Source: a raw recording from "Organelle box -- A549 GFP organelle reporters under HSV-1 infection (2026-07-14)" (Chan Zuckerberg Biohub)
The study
Live A549 human lung adenocarcinoma cells, each well carrying one GFP-tagged organelle marker, are left uninfected or infected with mCherry-tagged herpes simplex virus 1 (HSV-1) at MOI 3 and filmed on a spinning-disk confocal.

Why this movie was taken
It is one of 32 infected fields (wells C5, D5) with this marker, collected alongside 18 uninfected fields (wells A5, B5) as a survey of organelles during infection; it was not chosen for what it shows. Four panels show one field. Top left: GFP-tagged PNPLA2, a marker for lipid droplets (maximum projection, which may not span the cells' whole depth). Top right: label-free phase, one plane. Bottom left: the virus's mCherry, which fills infected cells, one plane. Bottom right: Hoechst (DNA), one plane. Six frames, at 0, 3, 6, 9, 12 and 15 h after virus was added; 0.351 µm per pixel. Cells can move, divide or detach unseen between frames. Fluorescence is reduced in size and shown at fixed contrast with gamma 0.7; the brightest parts can saturate. There is no correction for bleaching, drift or focus. Fields of one well may overlap.

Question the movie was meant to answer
Do the PNPLA2-GFP signal, cell shape, nuclear DNA staining and viral mCherry change over 15 h after HSV-1 is added, and if so, when and in which cells?

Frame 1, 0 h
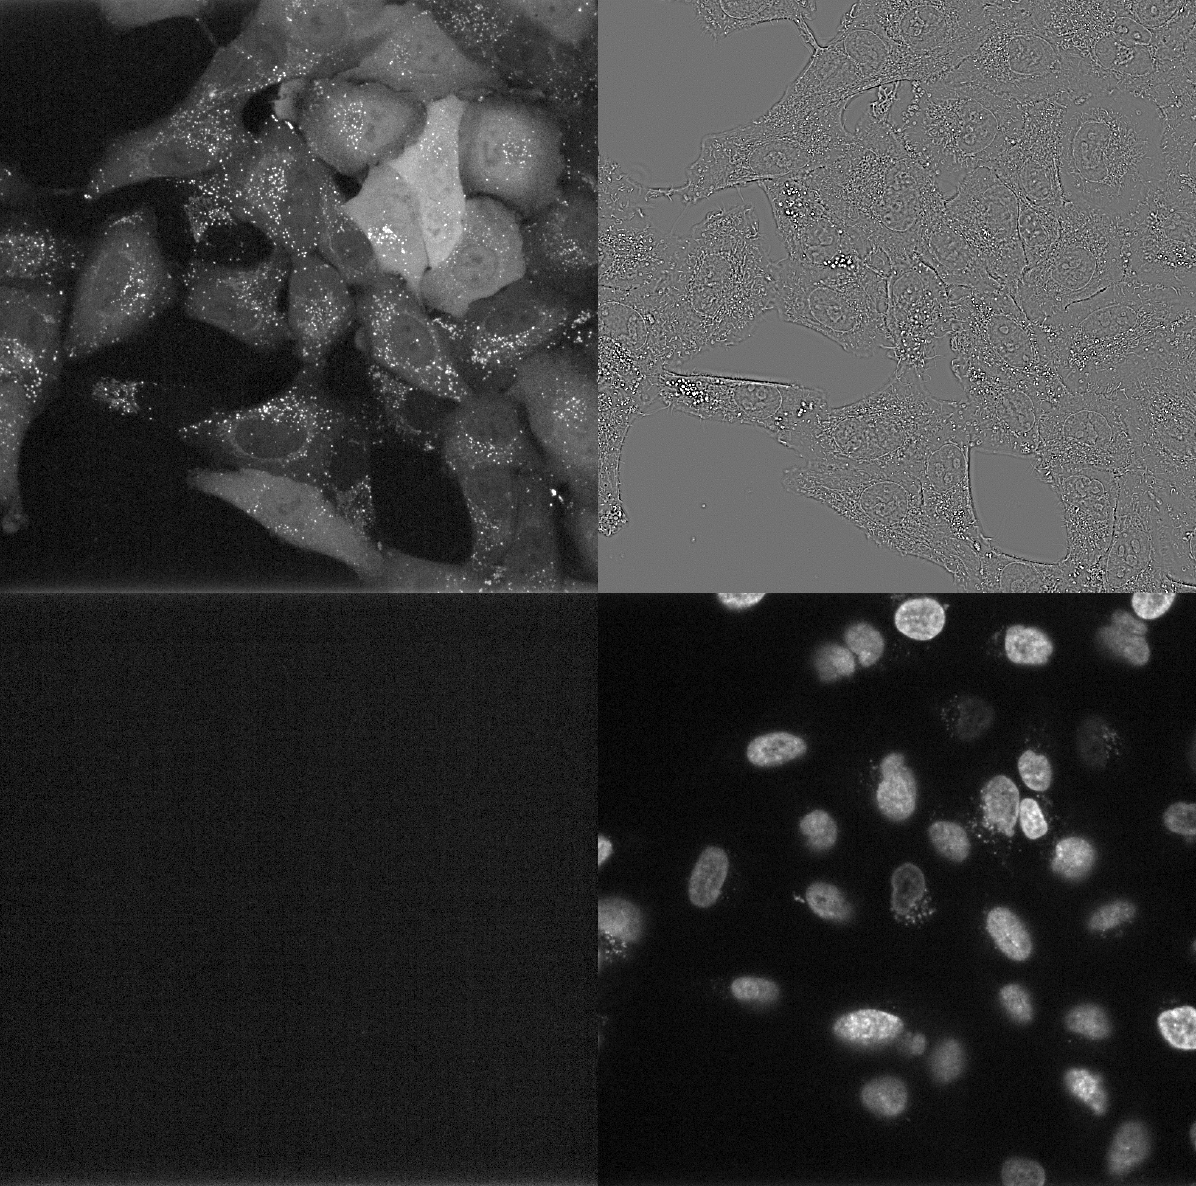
These A549 cells store neutral lipid as triglyceride in droplets, and PNPLA2 (adipose triglyceride lipase, ATGL) starts its breakdown by cutting off the first fatty acid. In other cells, the enzyme reaches droplets partly from the ER, so its GFP signal reports where the lipase sits, not directly how much lipid is stored or how fast it is burned. Here it marks many small puncta, often gathered beside the nucleus, over a diffuse pool; one cell also shows a rim around its nucleus, consistent with nuclear envelope or ER. The diffuse pool varies greatly between neighbours, and a few very bright cells probably just express more of the tagged protein.

HSV-1 delivers its DNA to the nucleus, where it is transcribed and replicated, reorganising host chromatin and drawing on host membranes and lipids for its envelopes. The experiment asks whether the lipase pattern, cell shape and DNA staining change as viral mCherry accumulates.

At the start, no cell has detectable mCherry, as expected before viral gene expression. The cells are flat, spread and joined in a sheet with gaps, and most nuclei are smooth ovals with textured interphase chromatin. A few nuclei stain weakly with Hoechst-positive specks in the surrounding cytoplasm, possibly dye held in lysosomes, so dim DNA staining alone cannot signal infection.

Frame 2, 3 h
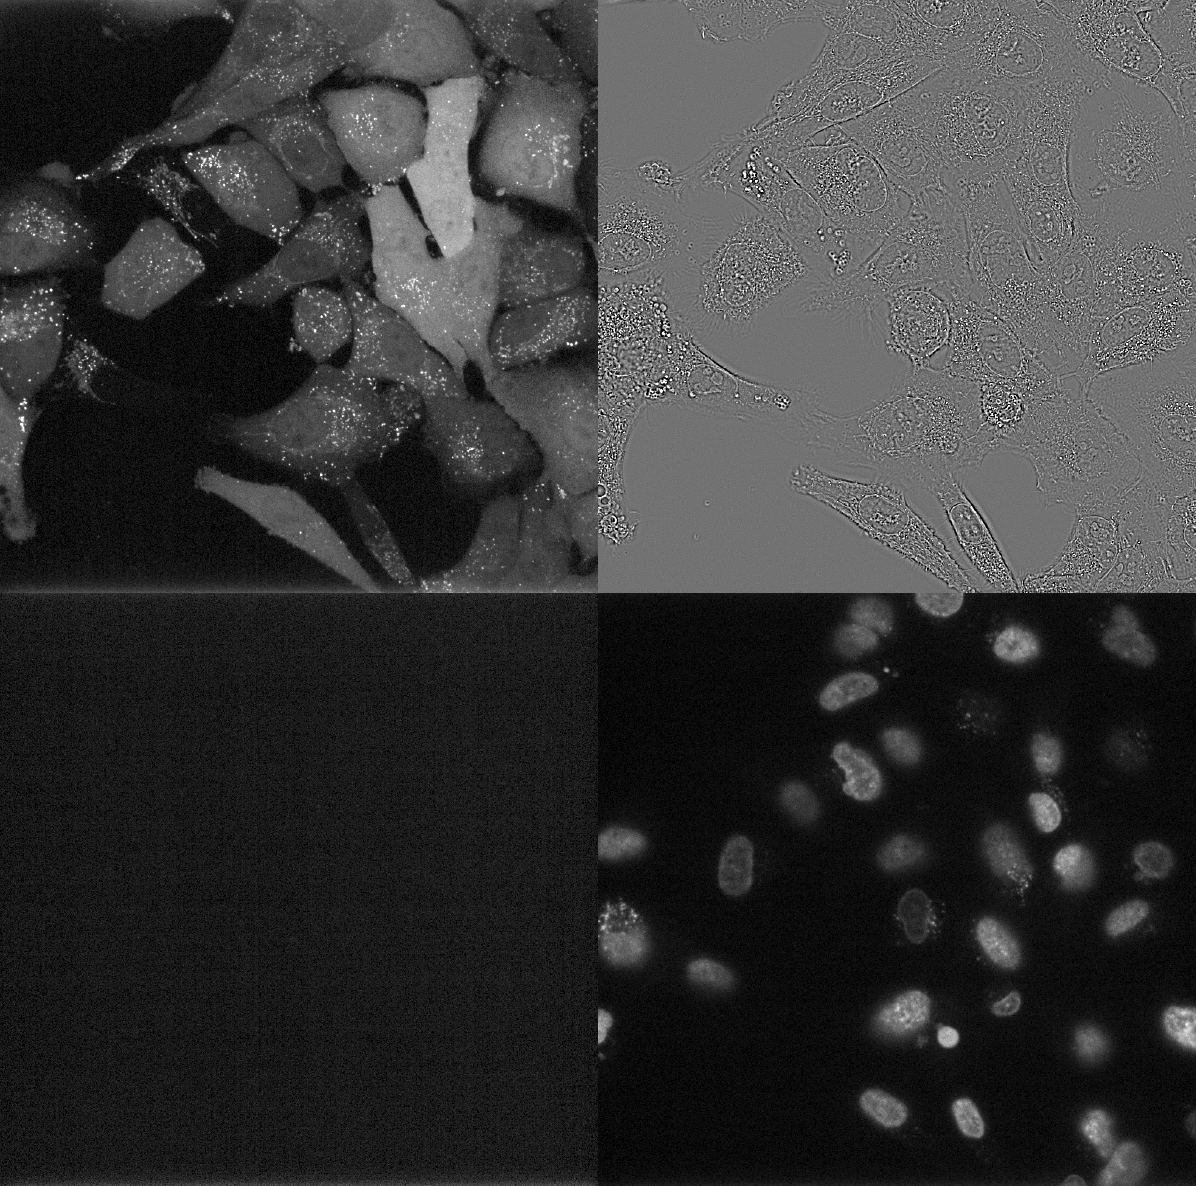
The cells are loosening their sheet before any viral mCherry is detectable. Several have drawn in their edges and become more compact, gaps have widened between former neighbours, including the two brightest lipase-expressing cells, and the area covered has fallen from about 71% to 64%. In three uninfected fields the cells held or increased their cover over the same interval, so ordinary migration and imaging stress do not readily explain it. Early HSV-1 effects on actin and adhesion could, as could a reaction to the inoculum itself. Absent mCherry does not mean absent infection: in Vero cells the viral regulator ICP4 is already in nuclear foci at 2 h (PMC6832731), and this reporter must still accumulate and mature.

PNPLA2 stays on many puncta, with no loss beyond that in uninfected cells. Its diffuse signal is stronger in some cells, perhaps because they are thicker after pulling in.

Most nuclei remain oval and textured; some look dimmer, but blur suggests partly a focus shift. One has shrunk to a small, rimmed crescent in a compact, granular cell, which may be dying or only rounding up. A compact bright DNA body lies beside another nucleus where small, dimmer bodies already lay at 0 h, so it may be a micronucleus or debris rather than newly condensed chromatin.

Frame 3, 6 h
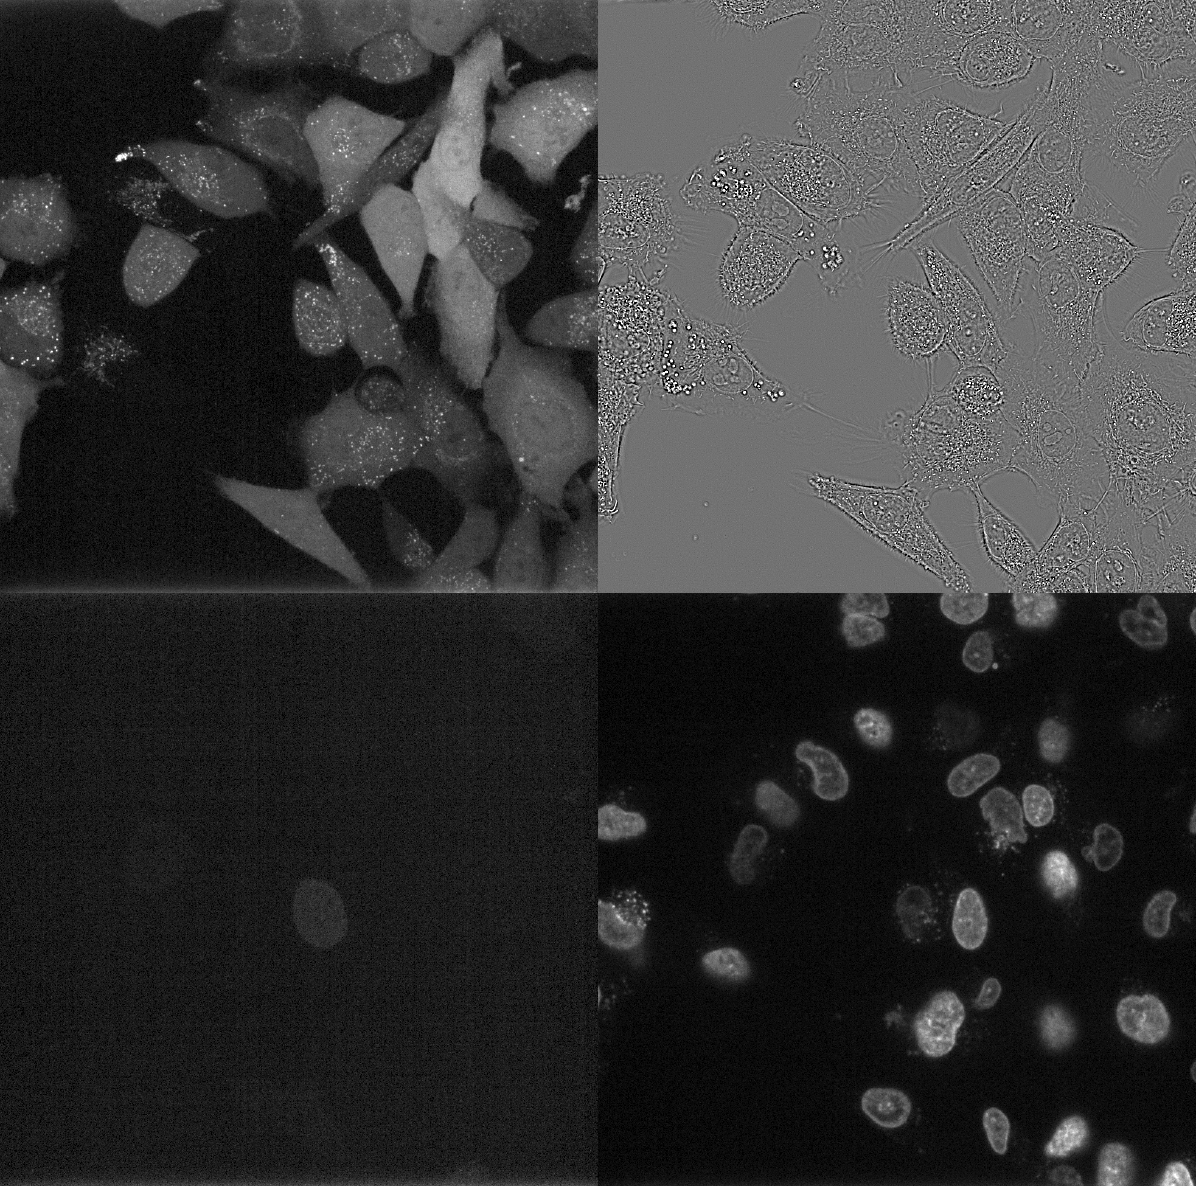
Viral gene expression has now reached a detectable level in a minority of cells. mCherry faintly fills one small, compact oval cell, and is weaker in at least four others: a second compact cell at the edge of the gap, a tapered cell, and two at the margins of the field. Early expression is therefore not confined to compact cells. Neighbours without signal may be uninfected, slower, or below detection.

The brightest cell was already compact at 3 h, with a dim, rimmed nucleus, so its rounding preceded visible reporter. In the second cell the nucleus has dimmed and its edge stands out, as expected if growing viral replication compartments push host chromatin outward, though these are not labelled. Several mCherry-negative nuclei also look rimmed; sharper focus contributes, but few nuclei in uninfected fields look this way at 6 h.

PNPLA2 is leaving its puncta across the field: bright puncta have fallen by nearly half since 3 h, whereas uninfected fields change little. Most of these cells lack mCherry, so the loss can precede the reporter. Lipase may be leaving droplets, or droplets may be shrinking. Puncta in the brightest positive cell look finer and ring the nucleus.

The sheet keeps opening as cells narrow and taper. The compact crescent-nucleus cell is still rounded and keeps lipase puncta, lying in a dark hollow that separates it from its neighbours' lipase signal.

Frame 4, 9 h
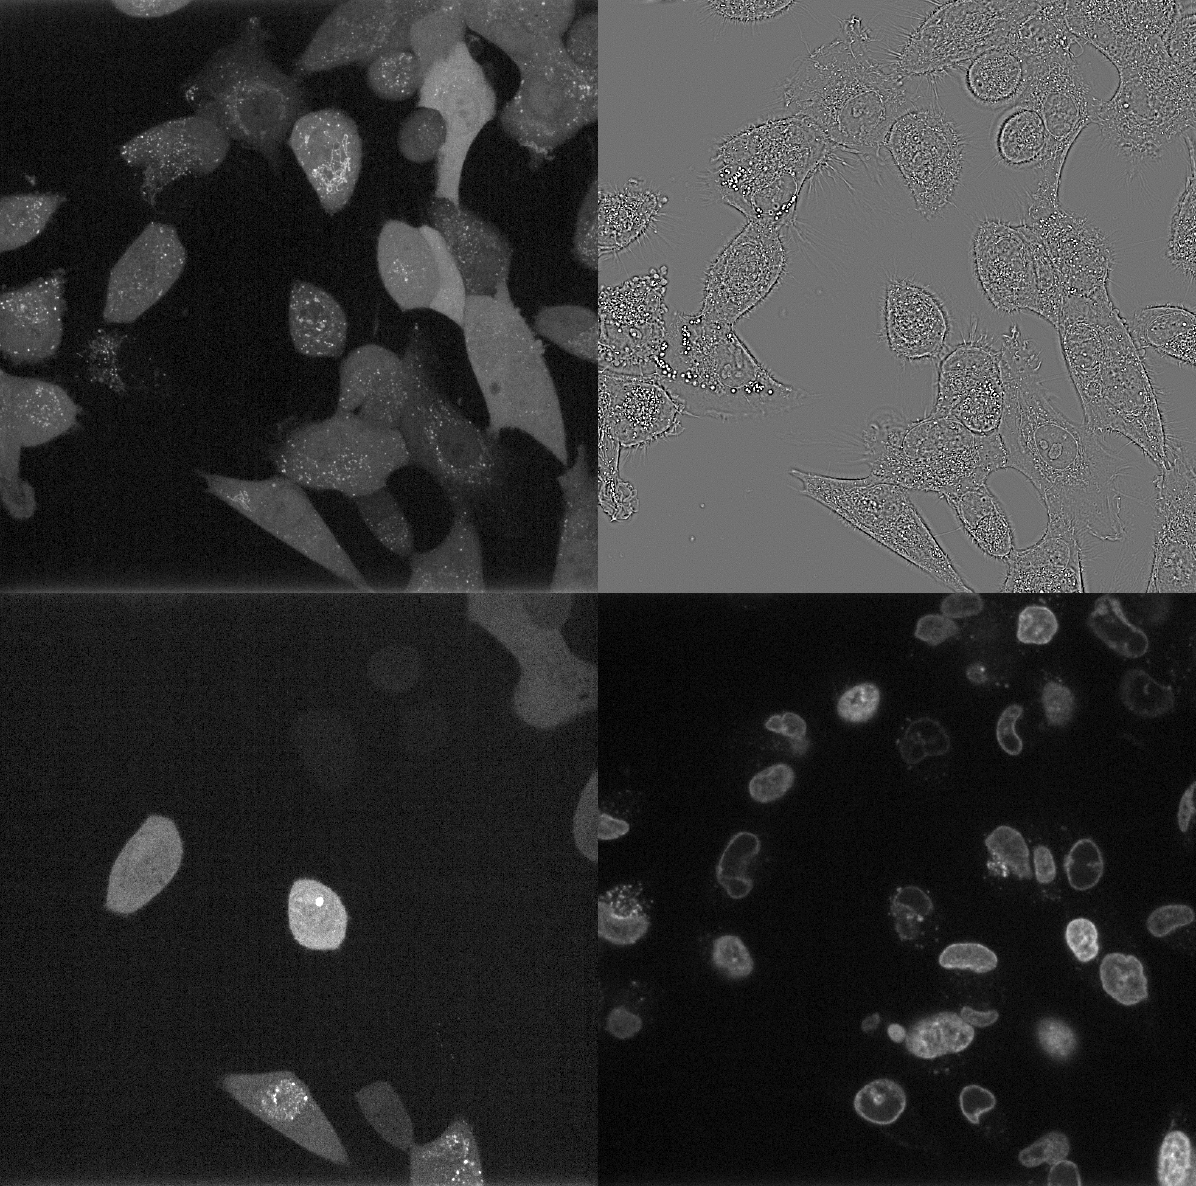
Viral gene expression has spread to about a third of the cells, out of step from cell to cell. The first positive cell is now bright with one intense focus; the other early cells have brightened, and several more carry detectable mCherry. In the tapered cell and one near it, mCherry also forms puncta, in the tapered cell clustered over the nucleus. These may be viral assemblies or reporter aggregates.

Two neighbours appear to have fused. At 6 h one was lipase-bright without mCherry and the other lipase-dim with faint mCherry; now both signals are even across the pair, no border shows, and two nuclei remain. HSV-1 glycoproteins can fuse cells in other work, though a membrane marker would be needed to confirm it here.

Many positive nuclei have hollow interiors and DNA-stained rims, strengthening the case for replication compartments displacing chromatin. One cell without detectable mCherry also has a hollow nucleus, so remodelling may precede reporter. A large negative neighbour stays spread, with textured chromatin.

PNPLA2 now marks a tangled, thread-like network in one faintly positive cell, and coarser, short structures in the first. Enzyme may have moved onto membranes, or droplets may be clustering. Other positive cells keep scattered puncta, so no single pattern emerges.

Cells round further, leaving retraction fibres. A neighbour has drawn in over the crescent-nucleus cell, largely closing the lipase hollow.

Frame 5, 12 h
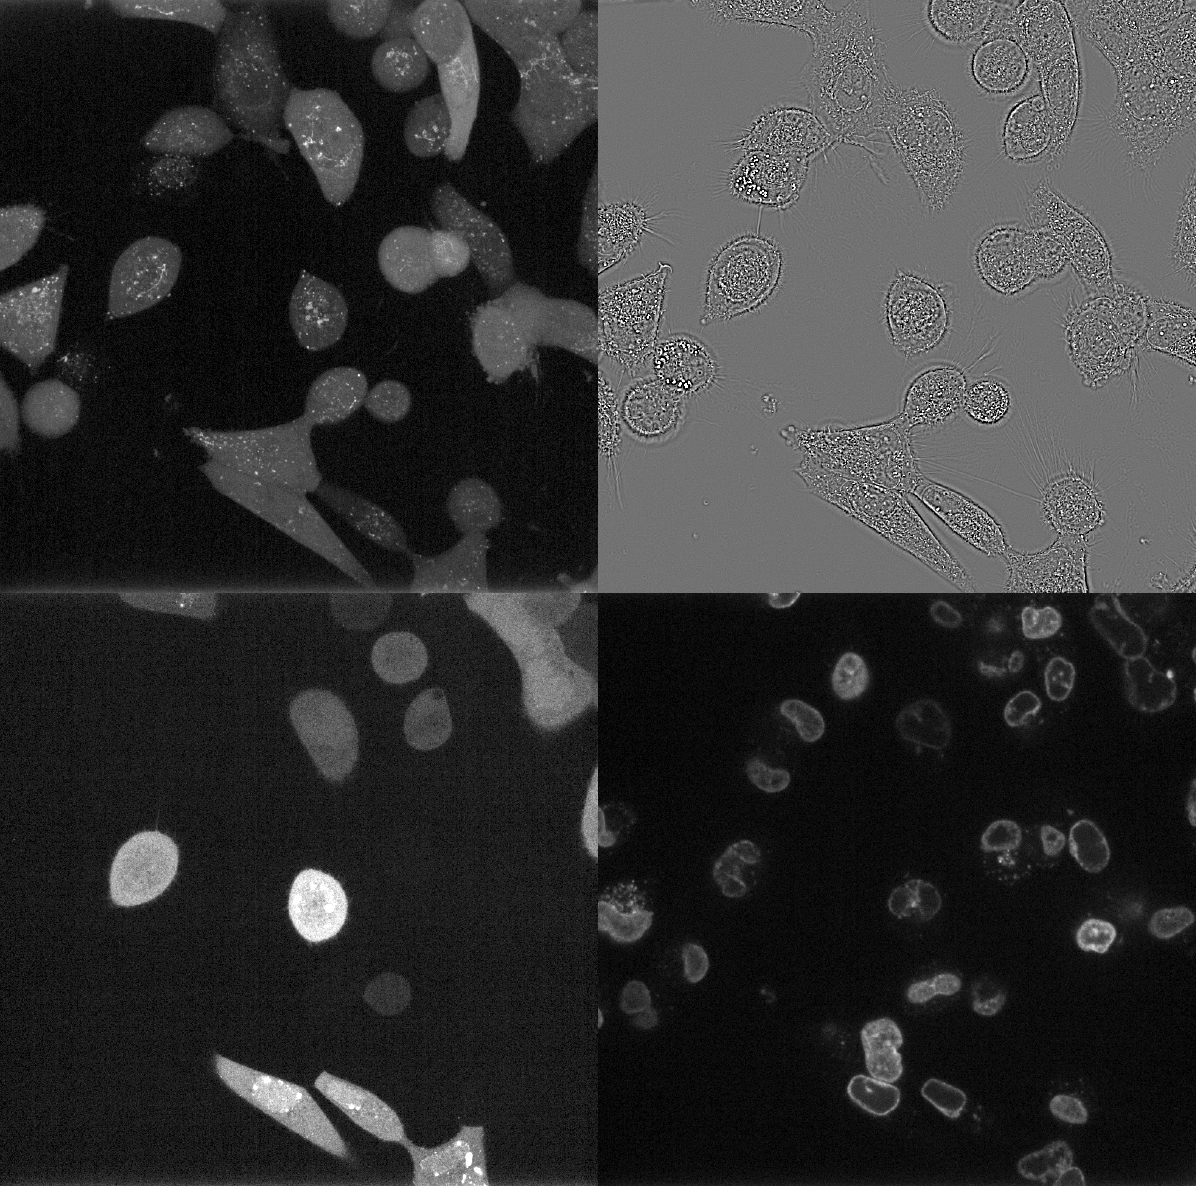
Viral gene expression is intensifying and reaching more cells, now nearly half of them. The early positives brighten, while the cell with the lipase network and two rounded cells near it go from barely detectable to clear mCherry; one of these rounded cells has an mCherry-excluding hole, probably a vacuole. In the tapered cell, mCherry puncta have become coarse patches over a hollow, DNA-rimmed nucleus. The nuclei of the first and second positive cells now look lobed, with thin DNA partitions, as expected if replication compartments enlarge and compress host chromatin. The hollow-nucleus cell that lacked mCherry at 9 h still lacks it.

PNPLA2 is changing on different schedules: threads now appear in the second positive cell, coarse clumps in the first, while the earlier network has broken into spots and short strands. Threads also appear in a narrow, lipase-bright cell with a hollow nucleus but no clear mCherry, so lipase redistribution, like chromatin remodelling, can precede the reporter. Lipase may be moving among membranes and clustered droplets; this cannot show altered lipolysis.

Rounding spreads, even to a cell lacking clear mCherry that has left long retraction fibres.

The crescent-nucleus cell now appears separate, rounded and faintly mCherry-positive. It had no signal in earlier frames, which favours infection over autofluorescence and shows it was not engulfed.

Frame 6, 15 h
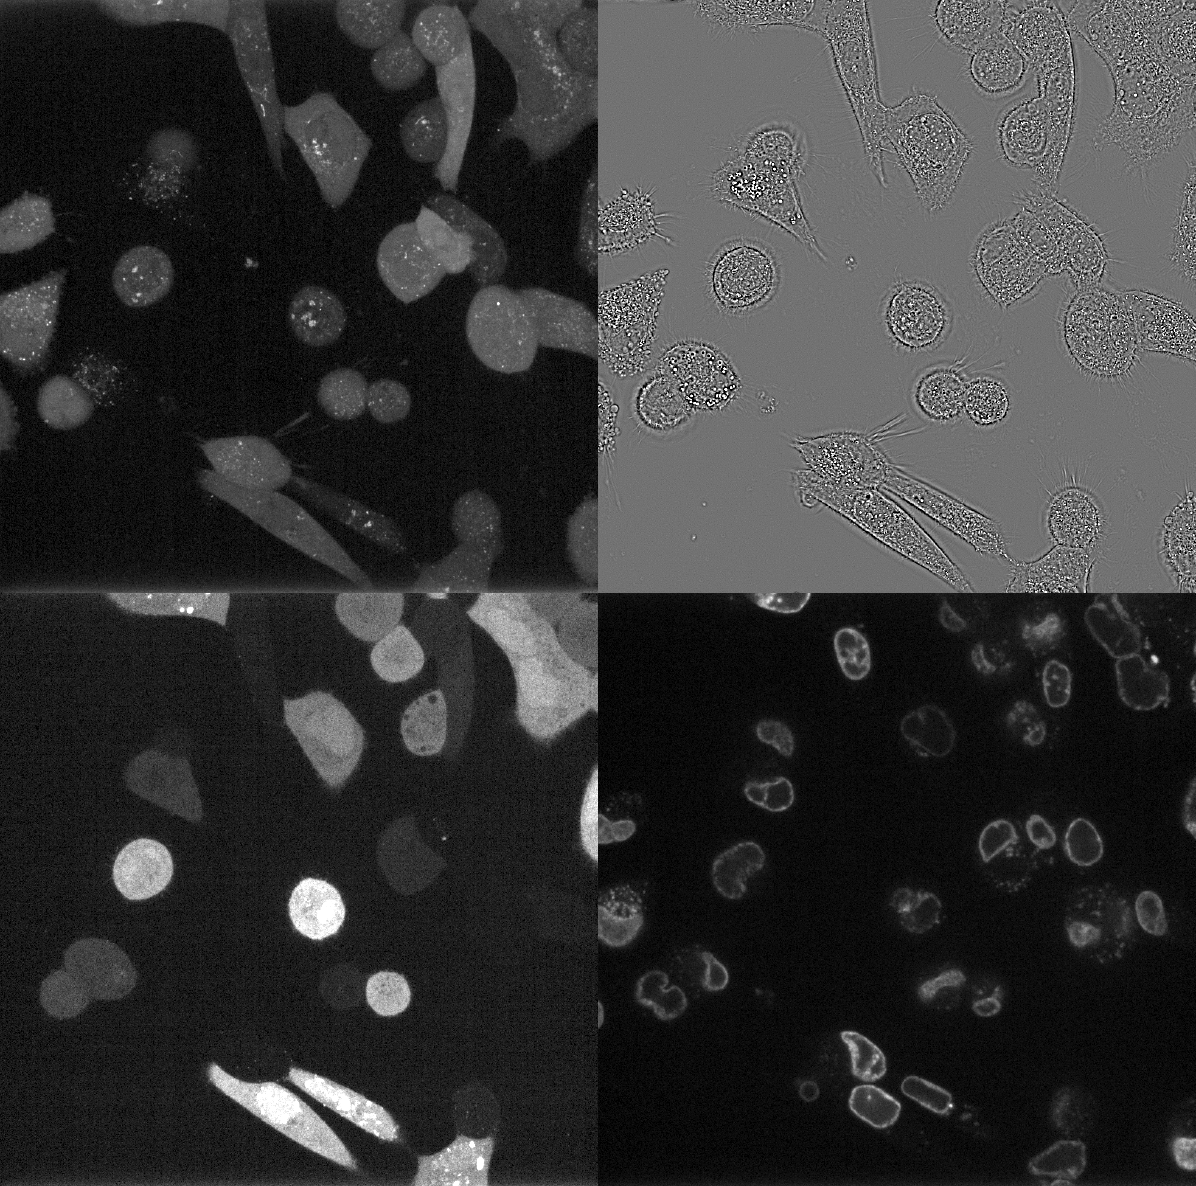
Infection is now visible in most of the field, roughly three quarters of the cells or more. Cells that were negative at 12 h carry faint to moderate mCherry, including the granular cells, their rounded partners and the narrow lipase-bright cell, while earlier positives brighten. In the tapered cell, mCherry now looks strong across the whole nuclear area, perhaps as viral or reporter protein accumulates there, but saturation hides whether patches persist.

Chromatin remodelling still runs ahead of the reporter. Two spread cells with textured nuclei at 12 h have narrowed or contracted and now show hollow, DNA-rimmed nuclei, one with only a trace of mCherry and the other with a signal too weak to separate from its bright neighbours. The cell whose nucleus was hollow at 9 h still has no mCherry. This fits replication compartments growing before reporter is detectable, although some infected cells may express little reporter.

PNPLA2 threads in the second positive cell have collapsed into a few spots, and the first cell holds several larger round bodies. Lipase-coated droplets may be merging or clustering, or enzyme aggregating, in cells now fully rounded.

The crescent-nucleus cell has brightened strongly, which supports productive viral gene expression in it. The positive cell with one mCherry-excluding hole at 12 h now has several, probably vacuoles.

